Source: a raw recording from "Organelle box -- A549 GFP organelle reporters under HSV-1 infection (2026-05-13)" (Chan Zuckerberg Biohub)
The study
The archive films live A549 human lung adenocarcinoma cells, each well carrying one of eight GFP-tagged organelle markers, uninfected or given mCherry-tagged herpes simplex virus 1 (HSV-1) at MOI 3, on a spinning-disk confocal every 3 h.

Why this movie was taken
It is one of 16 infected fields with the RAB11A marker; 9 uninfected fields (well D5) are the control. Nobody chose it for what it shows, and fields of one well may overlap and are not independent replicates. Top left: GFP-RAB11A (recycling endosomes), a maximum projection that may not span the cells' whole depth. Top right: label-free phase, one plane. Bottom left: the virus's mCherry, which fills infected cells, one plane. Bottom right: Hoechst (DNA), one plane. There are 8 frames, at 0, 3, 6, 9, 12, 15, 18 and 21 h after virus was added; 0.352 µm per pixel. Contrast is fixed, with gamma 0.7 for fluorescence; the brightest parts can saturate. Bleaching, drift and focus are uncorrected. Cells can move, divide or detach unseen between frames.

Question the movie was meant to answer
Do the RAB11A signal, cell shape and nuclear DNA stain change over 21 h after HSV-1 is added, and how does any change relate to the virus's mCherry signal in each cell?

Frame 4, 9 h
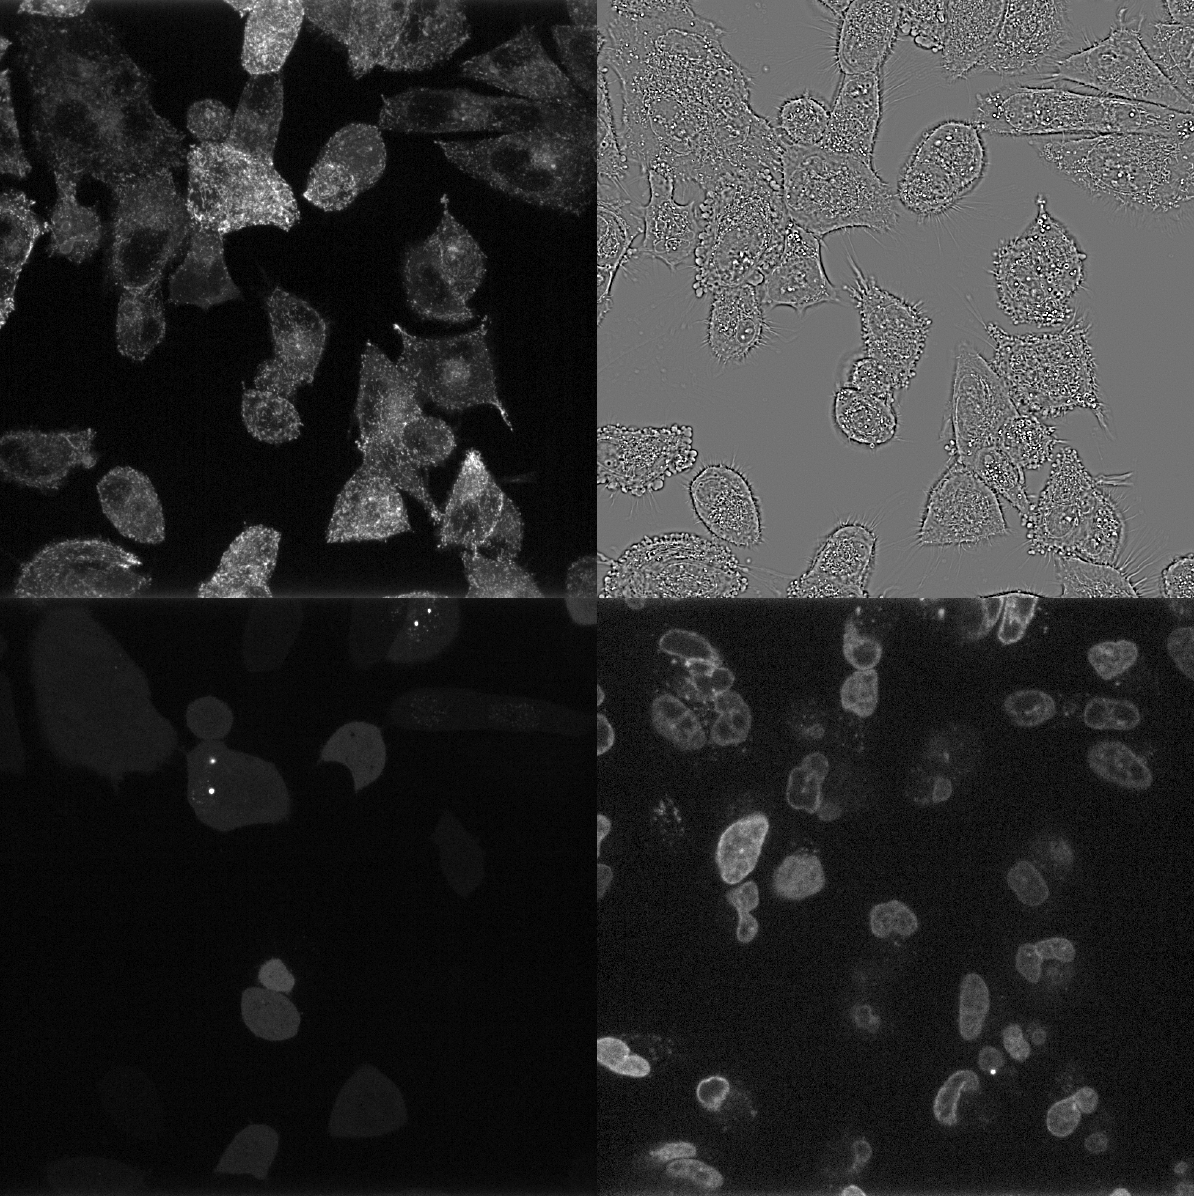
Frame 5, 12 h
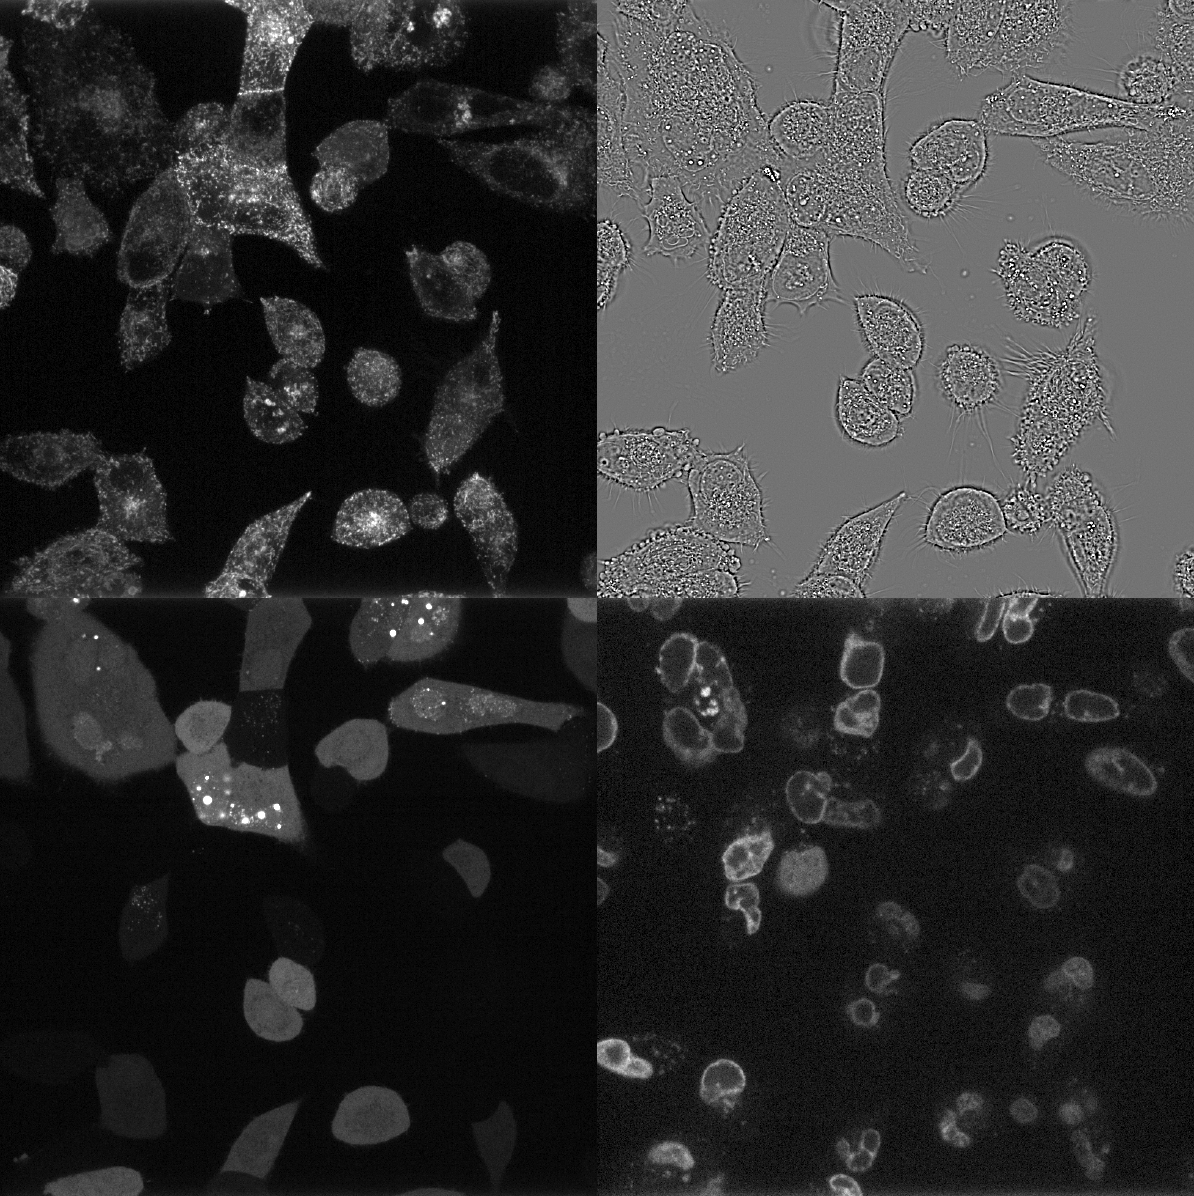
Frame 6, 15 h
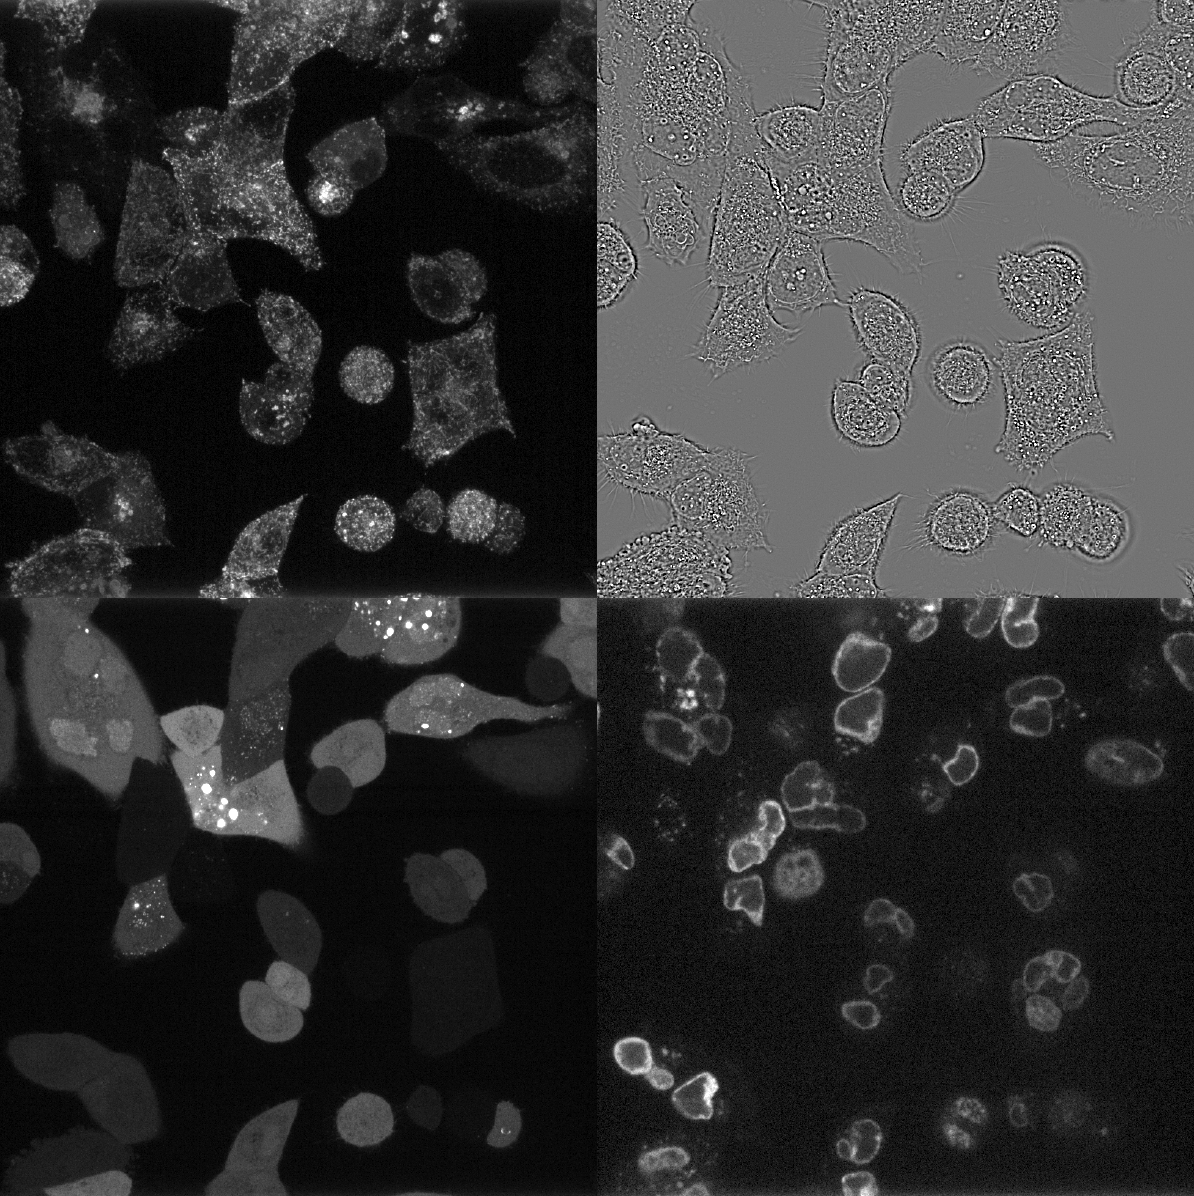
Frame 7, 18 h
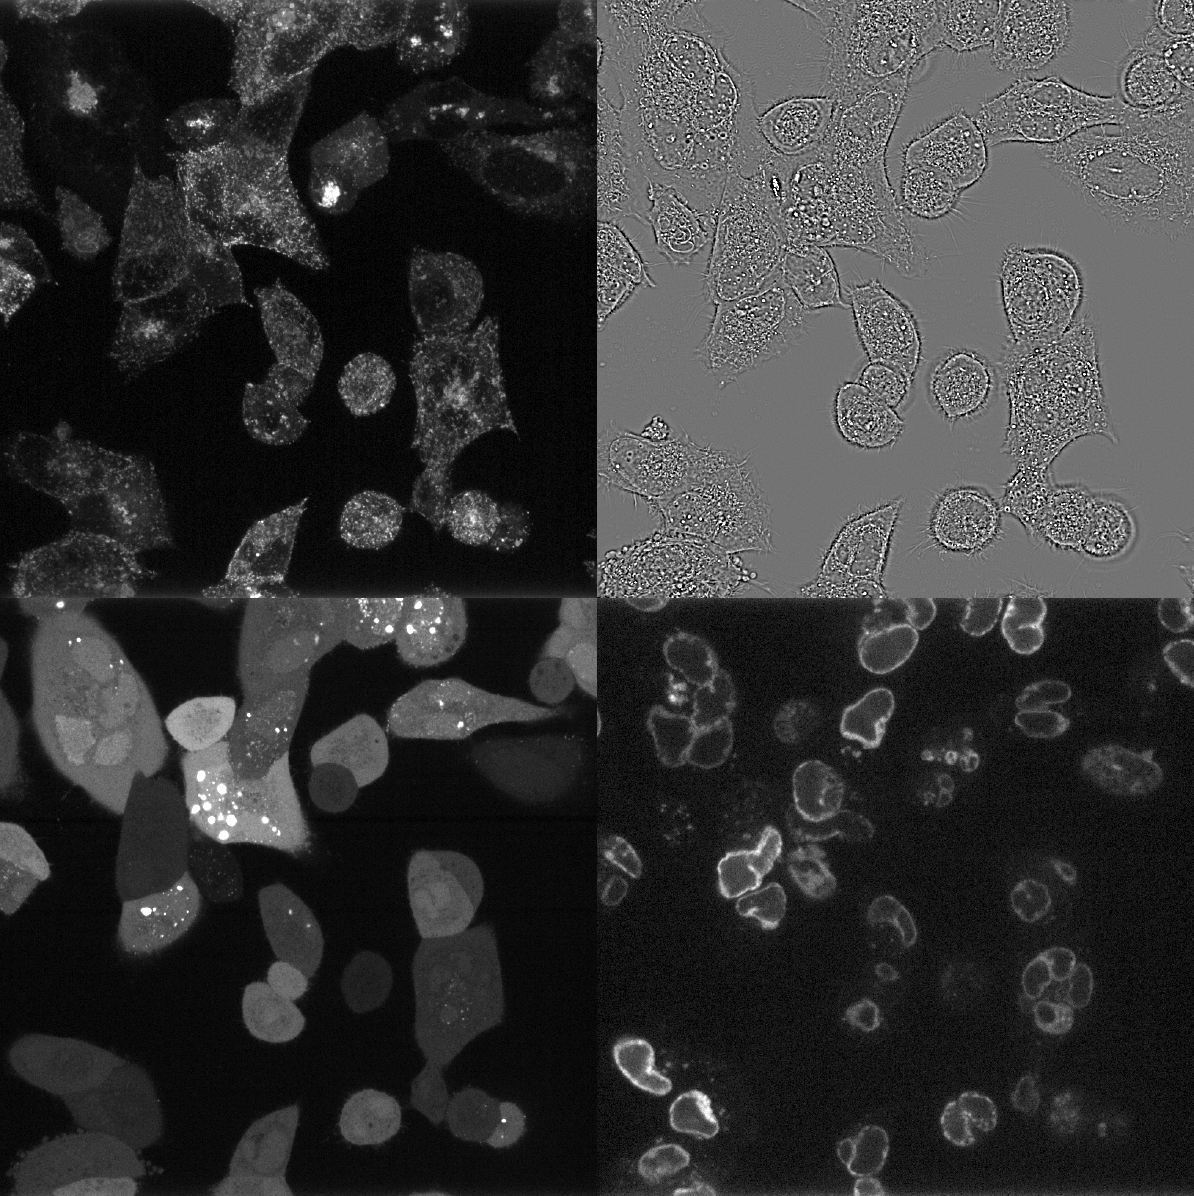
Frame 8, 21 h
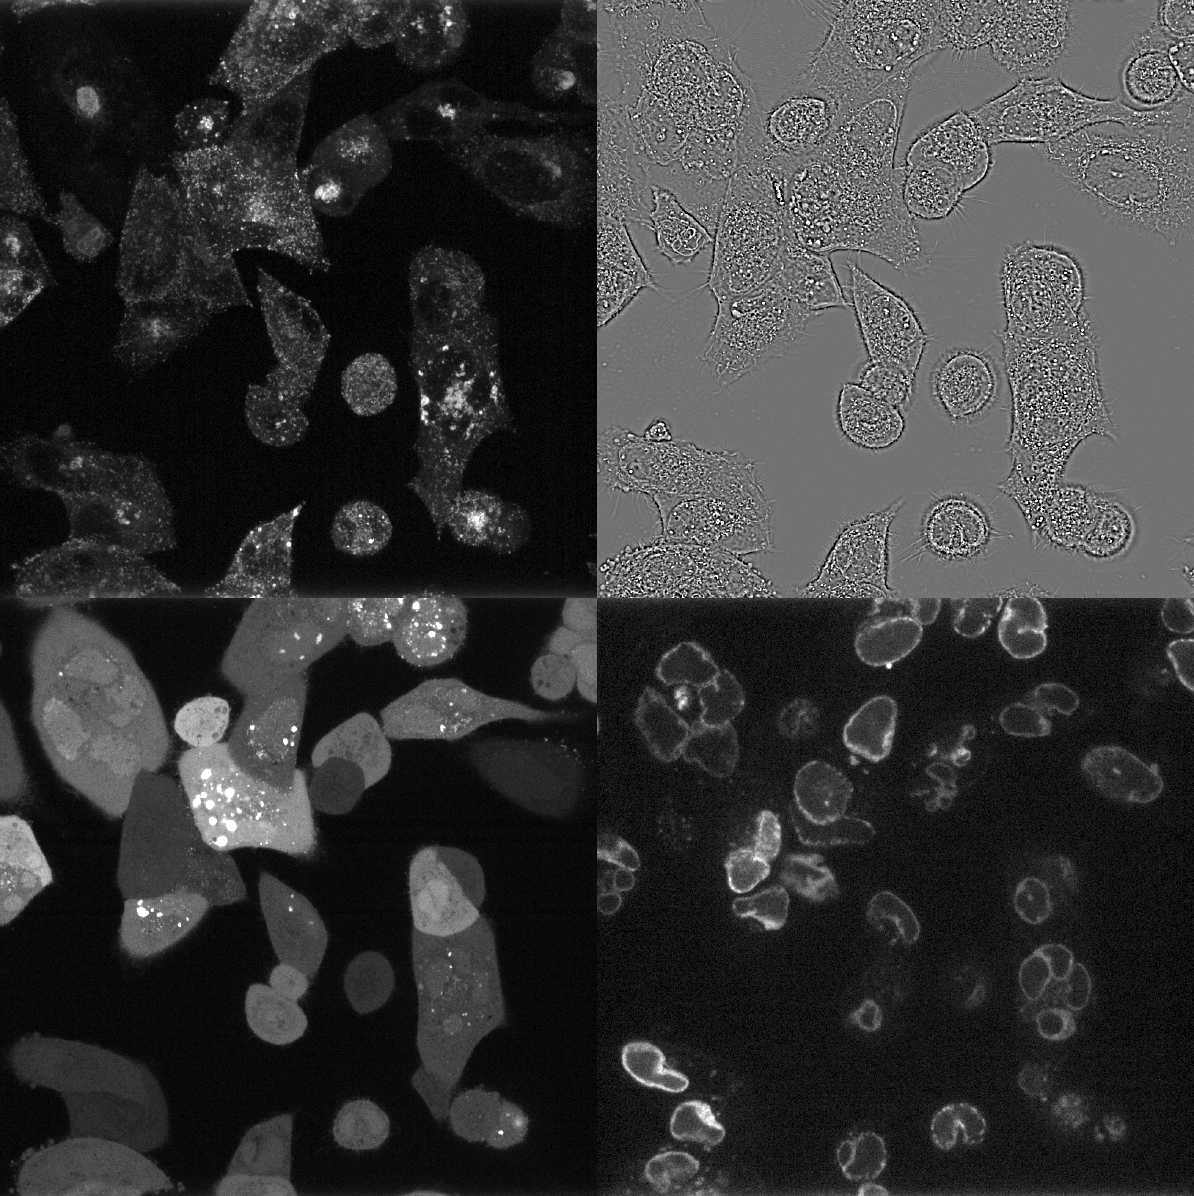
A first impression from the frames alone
Viral mCherry takes two stable forms in bright neighbours: large multiplying nuclear bodies or a diffuse fill. Frames: the central cell shows two bright foci at 9 h, while its diffuse mCherry is still weak. It has more than a dozen by 12 h, nearly all inside its two nuclear outlines, and still more to 21 h, with smaller ones outside the nuclei. The touching oval cell reaches similar brightness without comparable foci. A cell at the top edge also begins with few foci and gains many. Foci present before the diffuse signal is strong argue against simple overflow at high expression. Knowledge: herpesvirus nuclei can contain replication compartments and protein or capsid assemblies, but the background says only that mCherry fills infected cells. Inference: a nucleation event, a different viral genotype, or a host state such as being binucleate may decide whether mCherry condenses. The two early foci raise the untested idea of one seed per nucleus.

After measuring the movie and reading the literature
Viral red label clumps or fills, neighbours differ
Among herpes-infected cells of similar brightness, the virus's red label forms bright bodies in the nucleus of some and an even glow in others; the bodies look like the known clumping of a tagged viral shell protein, but what the label is attached to, and why cells differ, was not tested.

What was not tested comes first: nothing here identifies the protein carrying mCherry or the viral genotype, and without mCherry stacks foci may be missed outside the plane.

The central cell and its oval neighbour have nearly the same diffuse mCherry (0.19 and 0.21 at 12 h), yet only the central cell shows large nuclear bodies: two at 9 h, when the fill is 0.045, and fifteen at 12 h. The observation holds for this pair. Three details do not. Both first bodies sit in one lobed or overlapping nuclear outline, so one seed per nucleus is unsupported. The forms overlap, and some nuclei change class.

Focal and diffuse cells occur side by side in all three other infected fields opened, and foci are absent from two uninfected fields (0 of 64-92 nuclei per frame). At 21 h, 28-46 of 61 bright nuclei (>0.2) are scored without foci, an upper limit because the detector misses dense clusters. Brightness alone therefore does not decide the form. It is not irrelevant either: correlation at 21 h ranges from 0.01 to 0.31 with the scoring rule, an earlier score gave up to 0.57, and fields differ in sign. I withdraw any claim of independence. One multinucleate diffuse cell shows that many nuclei are not sufficient.

A three-nucleus cell in C_5_15 has grainy nuclei with a few saturating bodies at 9 h and almost no cytoplasmic signal, then more large bodies. Two weakly filled cells have dots along the cell edge, and one has a dotted nuclear rim. These resemble a tagged capsid protein: fluorescent VP26 in HSV-1 gives grainy then aggregated nuclei in a rising fraction of cells (PMC3432071). I infer such a fusion at about 75%. Bodies are brighter in phase in two fields from 15 h (for example 18 of 21 clusters in the main field at 21 h), but not in C_5_0 from 15 h (14 of 25 at 21 h) and only marginally in C_5_4, so dense matter is only suggested.

Why some cells only fill is open. A deliberate pseudorabies co-infection with VP26-mRFP and free red virus gives both appearances (PMC3116869), so a mixed stock is plausible (about 40%). One virus whose label is released or aggregates according to cell or stage is as plausible (about 45%). A clonal nucleation switch is possible but unsupported.

The record says only that mCherry fills infected cells. What is left as new is the coexistence of both appearances in this well. The practical point is modest: users should separate foci from fill before reading total mCherry as infection progress. Limits: one well, fields not independent, 3 h steps, saturation, imperfect segmentation.

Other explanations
1. One virus, cells differing in cleavage, stage or aggregation: about 45%, level with the mixed stock (see above). For: diffuse-to-focal switches; VP26 aggregation varies with cell line and time. Against: foci at almost no fill beside bright cells that show none.
2. Mixed stock: about 40%. No direct evidence; no genotype data.
3. Overflow at high expression as the sole cause: about 5%. Against: the pair of equally bright cells, foci at fill 0.01-0.045, many bright nuclei without scored foci (28-46 of 61). For: positive rho under absolute rules in two fields. Expression may contribute.
4. Nucleus number as the switch: under 5% alone; one multinucleate diffuse cell refutes it as sufficient, but frequencies were not counted. Other host states untested.
5. Replication compartments carrying mCherry: about 10%. No ICP8 stain; edge dots argue against.
6. One imaging plane hides foci in diffuse cells: could apply to the oval cell, whose Hoechst is out of focus, and so to the original pair; unlikely (about 5%) for all diffuse cells. No mCherry stack is shown, so not tested.
7. Bleed-through or autofluorescence: under 2%; none in uninfected fields and no consistent GFP or Hoechst counterpart (though single frames reach z 2-3).

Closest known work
Nearest: PMC3432071 (opened in parts), HSV-1 with fluorescent VP26. Same: grainy then aggregated nuclei, in a fraction of cells rising with time (GFP-VP26: 25% at 6 h, 70% at 10 h), dependent on tag and cell line; aggregates often lack capsids. Differs: other cells, known constructs, no evenly filled class in the parts read. Left as new: only that both appearances occur side by side in this A549 well.
PMC3116869 (opened in parts): pseudorabies co-infection, one VP26-mRFP virus (nuclear puncta, later cytoplasmic) and one red cytoplasm-filling virus. Same two appearances; deliberate, in neurons, another virus.
PMC5977239 (opened in parts): HSV-2 VP26-mNeonGreen, said to be genetically stable and without aggregation.
PMC7948757 (opened in parts): HSV-1 eYFP-ICP0/gC-mCherry; large cell-to-cell differences in stage at one time, which supports stage as a possible contributor.
PMC8123221 (not opened, abstract opening only): ICP4 condensates, for the replication compartment rival.

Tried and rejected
Rejected: independence of foci from brightness, claimed in my first draft on one relative rule and withdrawn after the rule sweep. Per-focus phase z scores treated foci of one cell as independent; replaced by clusters, with mixed results. A check stopped before the last rule at 21 h. One seed per nucleus: unsupported. Nucleus number as sufficient cause: refuted by one cell. First 12 h central-cell seed was off the cell. Segmentation merges or misses nuclei, and the detector misses dense foci. No paper found for loss of tag in an HSV-1 mCherry stock.
Image processing: neither maximum projection nor averaging made the foci, because mCherry is a single plane and contrast is fixed; gamma was undone before measurement. A single plane can hide foci, size reduction can merge or dim small ones, saturation compresses peaks, and 3 h steps can hide onset order.

